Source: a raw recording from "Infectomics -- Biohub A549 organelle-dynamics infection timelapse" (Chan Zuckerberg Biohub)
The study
Live A549 human lung adenocarcinoma cells carrying a fluorescent organelle reporter are imaged in 3D over time on the Mantis label-free and light-sheet microscope, uninfected or infected with Zika or dengue virus, to build a collection on organelle dynamics during infection.

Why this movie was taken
It is one of 12 uninfected control fields (no virus or vehicle added), to compare with dengue-infected wells (MOI 5). Top panel: green is TOMM20 (mitochondria), magenta the mCherry viral infection sensor. From general knowledge, not the record, such sensors are anchored in the endoplasmic reticulum and move into the nucleus once cut by the viral protease. Bottom panel: label-free phase of the same field, one plane. 0.168 µm per pixel; 32 frames, 24.9 min apart, from 5 h to 17.88 h after the other wells were infected. Frames listed as 5-6, 8, 24 and 27 are empty and black. Fluorescence is a projection that may not span the whole cell depth, shown at fixed contrast with gamma 0.7; the brightest parts can saturate. Bleaching, drift and focus are uncorrected. Fields of one well may overlap. Nobody chose this recording for what it shows; it may be uneventful.

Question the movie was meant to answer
Without virus, how do the mitochondria, the sensor's distribution and the cells' appearance behave over these hours, as a baseline for infected wells?

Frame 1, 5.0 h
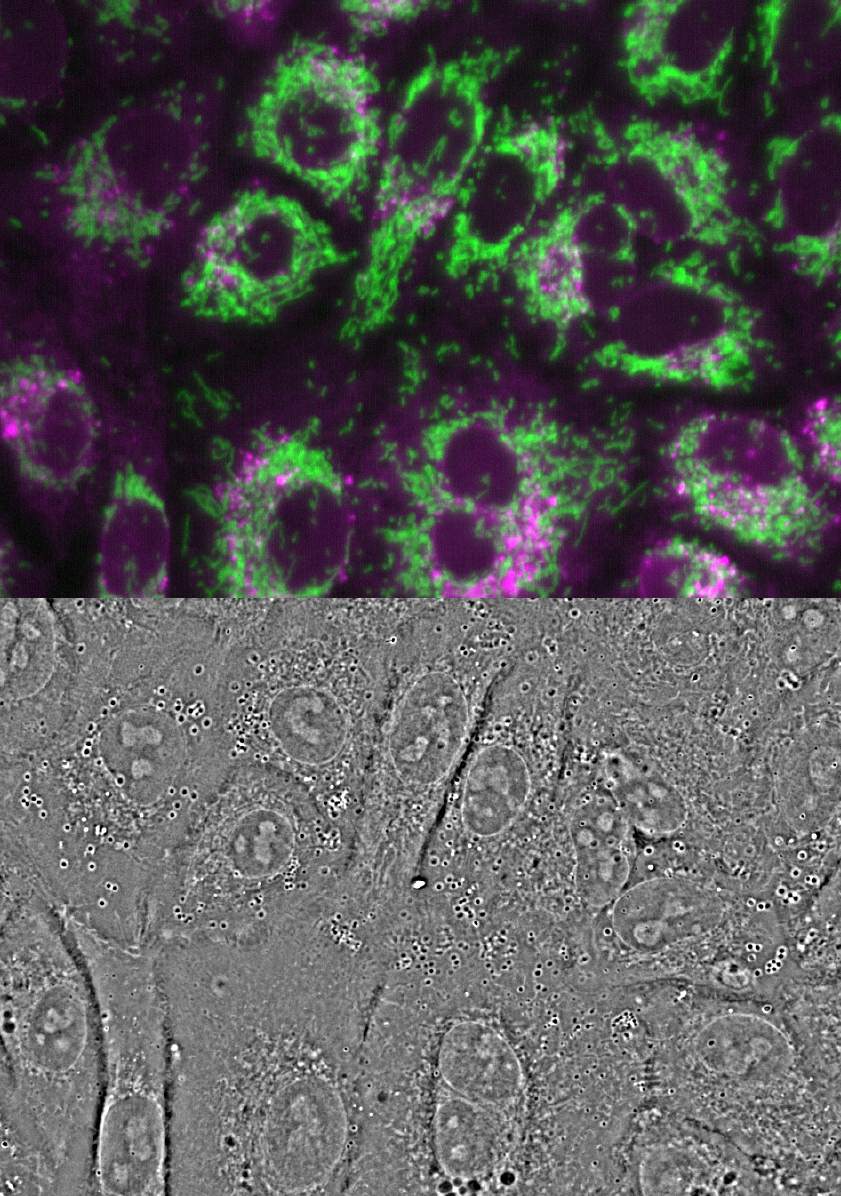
These A549 cells form a nearly confluent, flat epithelial layer, and each carries two reporters. TOMM20, part of the receptor machinery that admits proteins through the mitochondrial outer membrane, outlines a network that normally keeps remodelling by fusion, fission and transport along microtubules. The mCherry sensor is probably tethered to the ER and would be freed to enter the nucleus if a viral protease cut it. No virus is present here, so the field tests how much these features drift on their own.

The cells look healthy and in interphase: phase shows smooth nuclear envelopes and prominent nucleoli, a sign of active ribosome production, with no rounded mitotic cells. Mitochondria crowd around the nuclei as short rods and tubules, often denser on one side, and thin out into scattered single pieces in the spread periphery. Two nuclei pressed together within one mitochondrial mass suggest a binucleate cell, though two close neighbours are possible.

The sensor is faint across cytoplasm and nuclei, with no nucleus standing out as it would after cleavage. Its brightest signal is juxtanuclear puncta, strongest beside the paired nuclei; these are probably lysosomes or Golgi-region compartments, since mCherry survives acidic degradation. The small refractile granules in phase are probably lipid droplets or vesicles.

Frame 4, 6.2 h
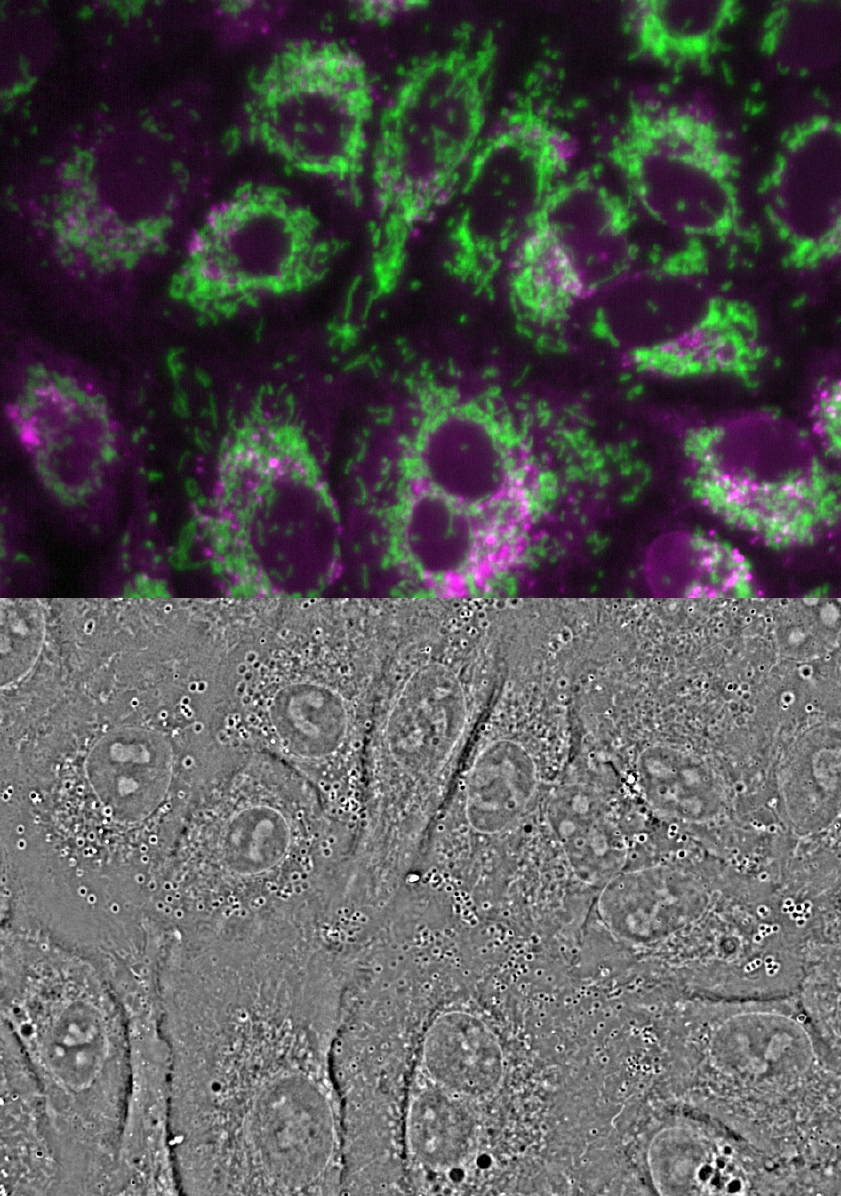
The layer stays in interphase, but its cells keep crawling past one another. The slender cell at the lower edge is the clearest mover: its nucleus leaves the field within about an hour, a shift of over 10 µm that its neighbours do not share, so this is migration rather than stage drift. A narrow strip of its cytoplasm remains wedged between the adjacent cells.

Mitochondria redistribute as cells change shape, probably carried along microtubules. One cell's one-sided mass extends around its nucleus, while its neighbour's gathers into a compact cluster at one end. Both rods and tubules persist; slight defocus prevents a judgement about fragmentation.

The paired nuclei move together inside one mitochondrial mass, strengthening the binucleate reading, and sensor puncta stay beside them. A cell entering at the lower edge has a nucleus with more diffuse sensor than most. Without virus, this probably reflects differences in expression, some uncleaved or degraded sensor, or out-of-focus signal, so modest nuclear brightness alone cannot indicate infection.

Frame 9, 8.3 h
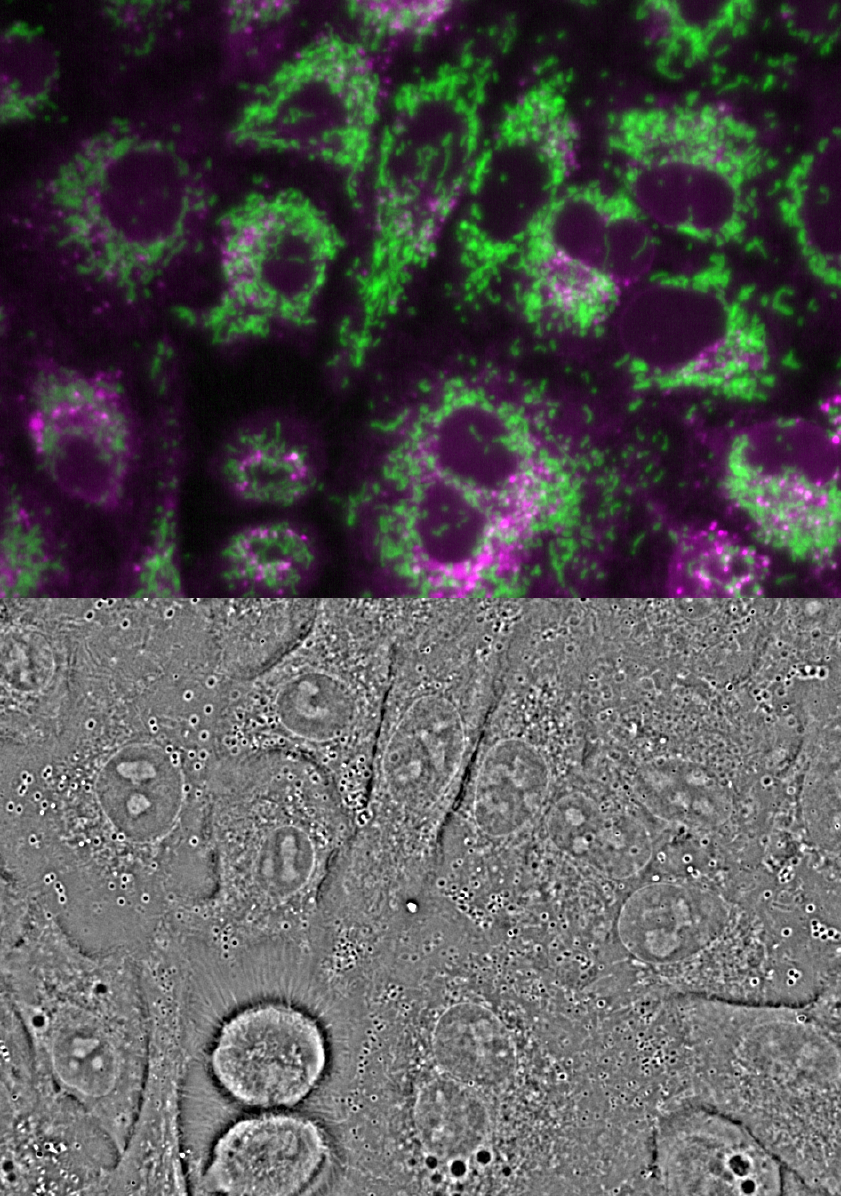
One cell has divided, so the uninfected layer is still proliferating. The large cell beside the binucleate one was flat at 7.5 h, with its nucleus still outlined; 50 minutes later two round, similar-sized daughters occupy its place. Fine radial lines around them in phase are probably retraction fibres, which mark the old footprint and can guide respreading. The emptied fluorescence there fits withdrawal of the thin cytoplasm. Rounding, chromosome segregation and furrowing fell between usable frames. Another cell, cut off at the upper corner, is rounded at 7.5 h and flat with an outlined nucleus again by 8.3 h; so brief a rounding fits mitosis, though no furrow is seen.

Both daughters receive TOMM20-labelled mitochondria and sensor puncta, arranged around dim centres that probably hold the chromosomes or re-forming nuclei. Their small, dim mitochondrial mass partly reflects tall cells exceeding the imaged depth, so it does not show mitochondrial loss.

The binucleate cell stays undivided. A neighbouring nucleus is pinched into two lobes: the faint sensor rim at its envelope is notched at the waist, as it already was at 5.0 h, so this is nuclear shape and not a new split. No interphase nucleus gains marked sensor signal.

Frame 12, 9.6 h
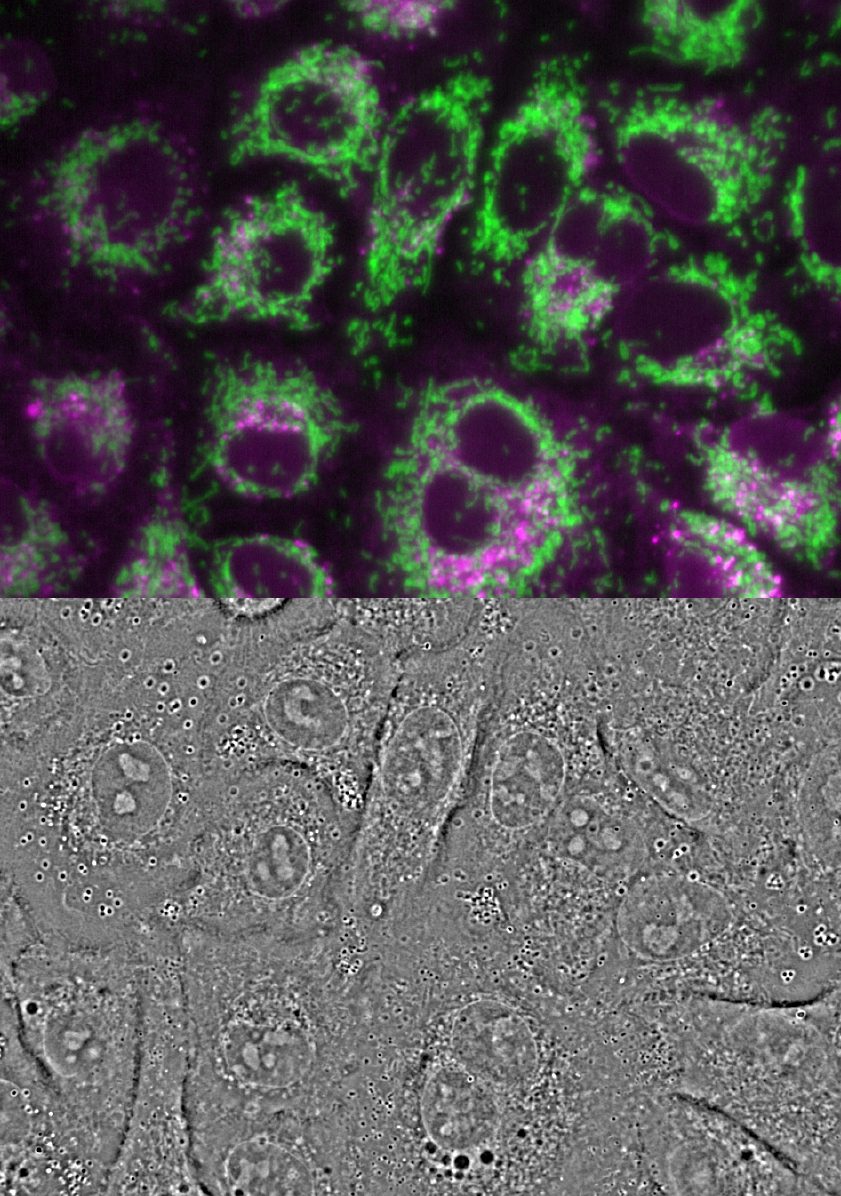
The two daughters leave mitosis and rebuild flat, interphase-like cells, with the fastest change in the first 25 minutes. By 8.7 h they have already lost their tall, round shape and spread over the area marked by the retraction fibres, probably by renewing adhesion to the substrate as cortical tension falls. Several nucleoli are clear in each daughter nucleus by 9.6 h, consistent with early G1 and restarting ribosome production.

TOMM20-labelled mitochondria spread outward as tubules from compact rings. Part of their apparent recovery comes from flattening, which brings more of the cell into the imaged depth. Sensor puncta first lie on both sides of each nucleus. In the upper daughter they then gather into a band on the side away from its sister, probably where the centrosome, at the old spindle pole, collects Golgi and lysosomes by dynein transport. The lower daughter is too cut off by the field edge to compare fully.

The daughters' nuclei show only modest sensor signal, so division without virus does not mimic strong cleavage. The binucleate cell persists, and its neighbour's nucleus keeps two lobes joined at a notched waist. By 9.6 h another cell, cut off at the upper edge, has rounded over radial fibres and may be entering mitosis.

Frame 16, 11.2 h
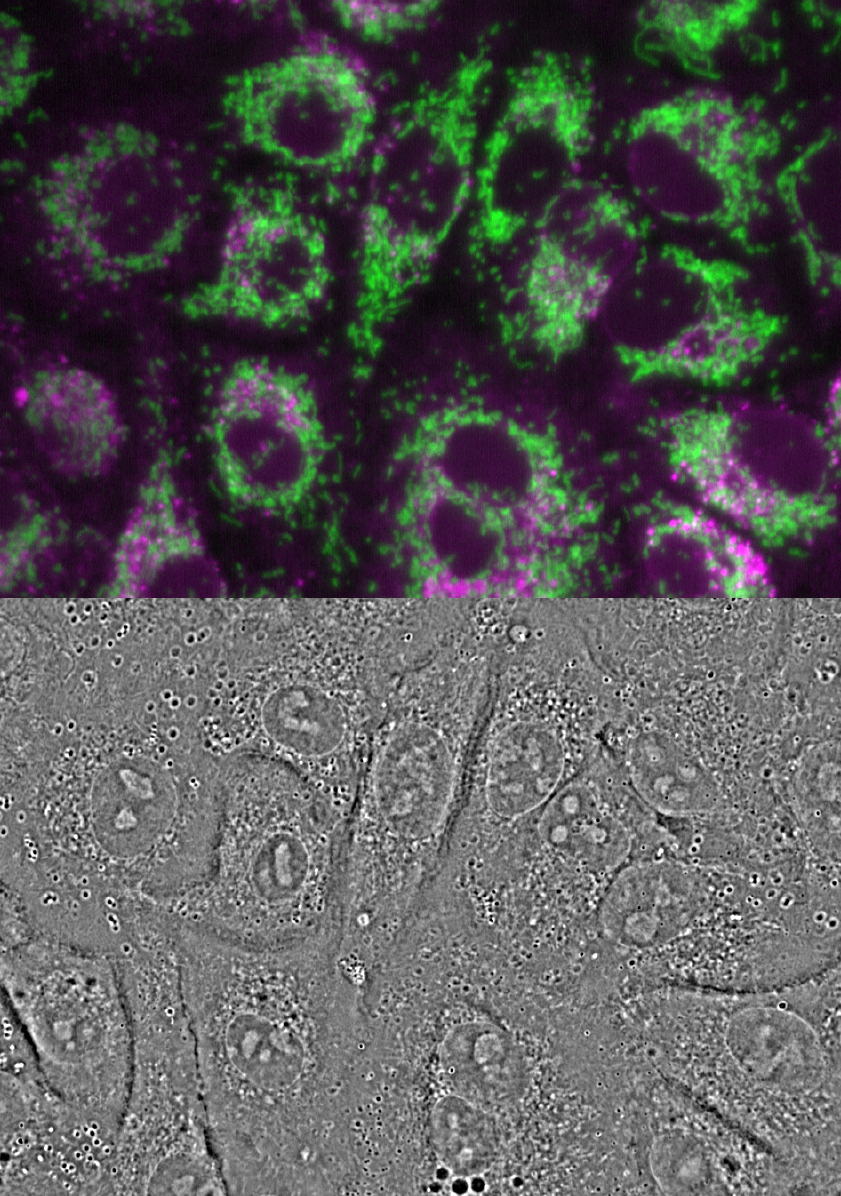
The uninfected layer is reorganising rather than entering an obvious stress state, and the two daughters are separating. The lower one slides about 7 µm away from its sister between 9.6 and 10.4 h, until only a sliver of its nucleus remains in the field, while the sister stays near its previous position, so this is mostly active migration. The remaining daughter keeps a flat, nucleolated nucleus. Its sensor puncta loosen from a compact band into a broader juxtanuclear patch, and mitochondria surround the nucleus more fully, probably as the Golgi, lysosomes and mitochondria spread along a re-established interphase microtubule array. The cell at the upper edge is still round at 10.4 h and mostly flat by 10.8 h, a brief rounding that fits mitosis, though its outcome is out of view.

The binucleate cell shifts toward the lower edge with both nuclei still paired and large refractile droplets, probably lipid, alongside. The area of its brightest sensor puncta roughly halves from 10.0 to 11.2 h while puncta elsewhere hold steady, so field-wide bleaching is unlikely. Its peripheral tubules look shorter, but focus and position also change, so I would not call this fission. The nucleus just above it stays two-lobed, with a single outline in phase.

No nucleus gains strong sensor signal, so migration and post-mitotic remodelling do not mimic cleavage here.

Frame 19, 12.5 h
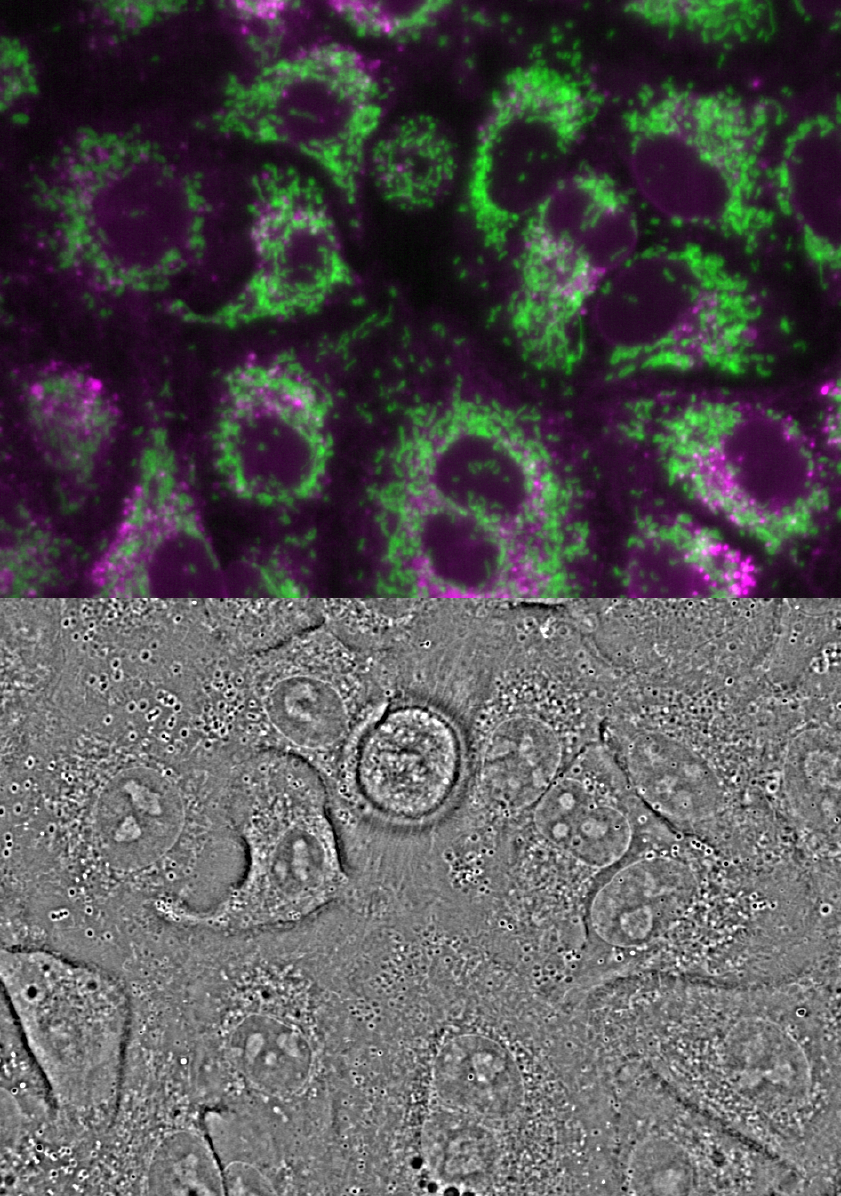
A second cell is seen entering mitosis, so the uninfected layer keeps cycling. The spindle-shaped cell in the upper layer narrows slightly until 12.1 h, with polarised mitochondria and an outlined nucleus whose nucleoli have faded, suggesting prophase; it then rounds completely within 25 minutes. Cortical actomyosin tension and loosened adhesion probably drive this; radial retraction fibres remain over its dark former footprint. No nuclear envelope is evident, and irregular central material is probably condensed chromosomes. A short bar across the middle could be a metaphase plate, but DNA is unlabelled, so prometaphase is equally possible. No furrow is visible.

Its TOMM20-labelled mitochondria change from dense, aligned tubules to short, separate rods dispersed through the cell. In other cells, CDK1 with cyclin B phosphorylates Drp1 and drives mitotic fission, which helps both daughters inherit mitochondria (PMC10378656). Limited depth probably contributes to the dimness and may exaggerate the fragmentation.

One neighbour extends mitochondria-bearing cytoplasm beside the rounded cell; another deepens a concave edge while keeping a thin tail, as in uneven retraction. The binucleate cell persists, and no interphase nucleus gains strong sensor signal.

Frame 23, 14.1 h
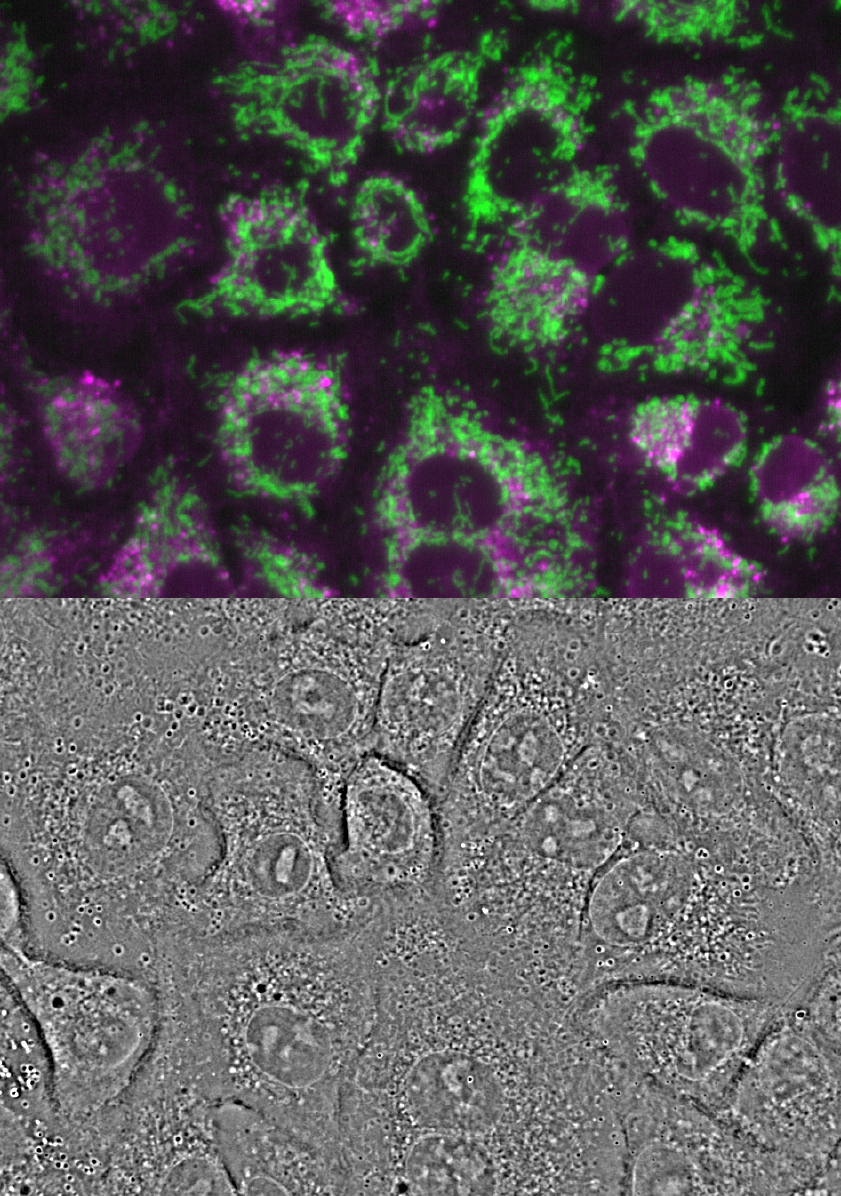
The uninfected layer completes two more divisions. The cell that rounded earlier has two daughters by 12.9 h, supporting the mitotic reading. The upper one flattens within the next 25 minutes, but its sister is still compact at 14.1 h, perhaps because neighbours limit its room to spread. Both now carry longer TOMM20-labelled tubules in place of the dispersed mitotic rods, consistent with renewed fusion, although flattening also improves the view.

A cell beside the binucleate one is flat at 12.9 h, round at 13.3 h, two daughters at 13.7 h and largely respread by 14.1 h. Its daughters both gather sensor puncta on the nuclear side roughly away from the sister, as in the first division. The upper pair differs: at 13.3 h their puncta lie mainly on the sides facing each other. Old spindle poles could collect the first kind of patch, but the facing puncta show that this is not a fixed rule.

The newest nuclei have more diffuse sensor than most, but their mother's flat nucleus was already among the brighter ones before it rounded. Most of the difference is therefore inherited, with compact daughter cells adding slightly at first. The binucleate cell remains undivided.

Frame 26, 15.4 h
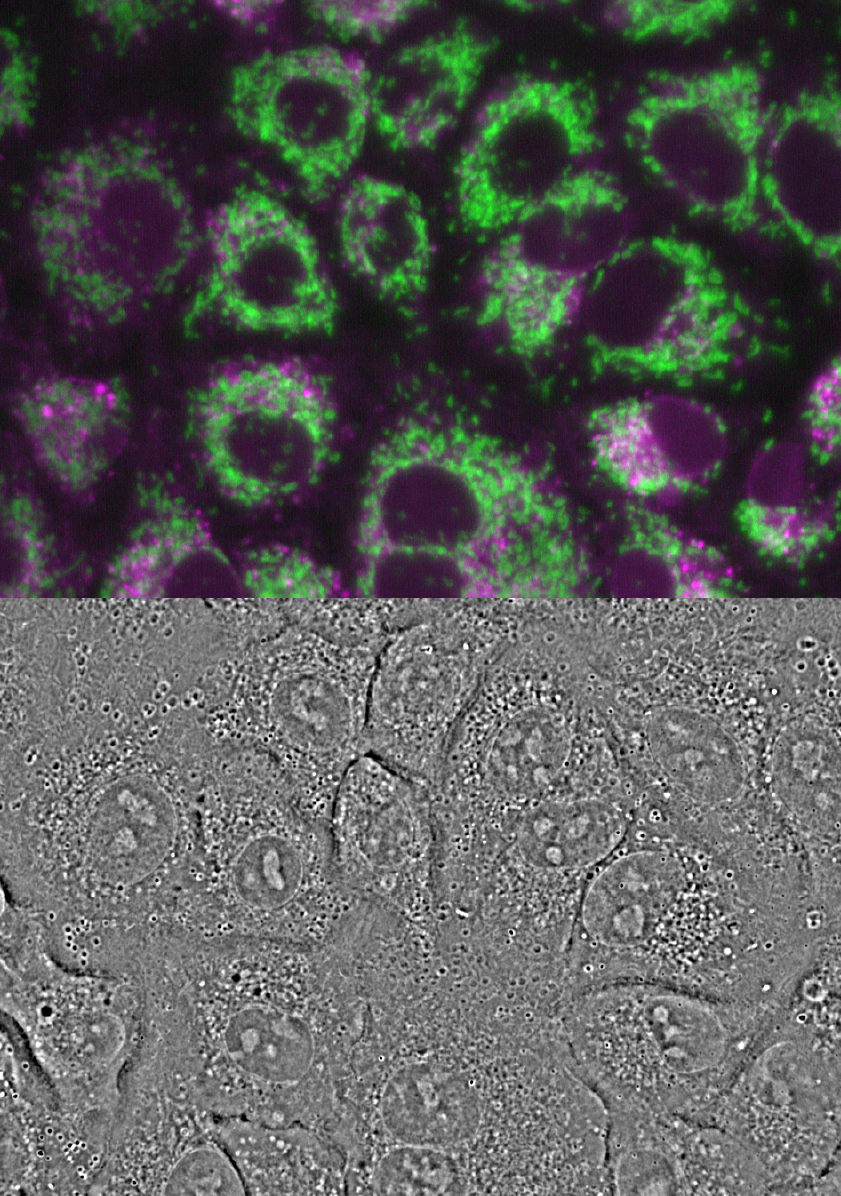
The newest daughters, beside the binucleate cell, are growing into early interphase, and no further division is visible. The left daughter's nucleus enlarges markedly, mostly by 15.0 h, and shows a few prominent nucleoli, consistent with nuclear import, chromatin decondensation and renewed ribosome production. Its mitochondria and sensor puncta stay on the side away from its sister, so cytoplasmic reorganisation lags behind nuclear expansion.

The compact daughter of the earlier upper division finally spreads. Its thick edges fade, a ridged fan of cytoplasm appears at its lower end, and its mitochondrial ring lengthens. Its delay was therefore temporary, consistent with crowding by its neighbours.

As both newest cells flatten, their diffuse nuclear sensor settles to about one and a half times that of neighbouring nuclei, the same excess their mother showed before dividing. Cell thickness and mitosis therefore explain little of it; inherited expression or a background pool of free sensor is more likely, and neither requires virus. Mitochondria elsewhere look shorter and blurrier and fewer overlie nuclei, but a focus change could produce this, so I would not infer fission.

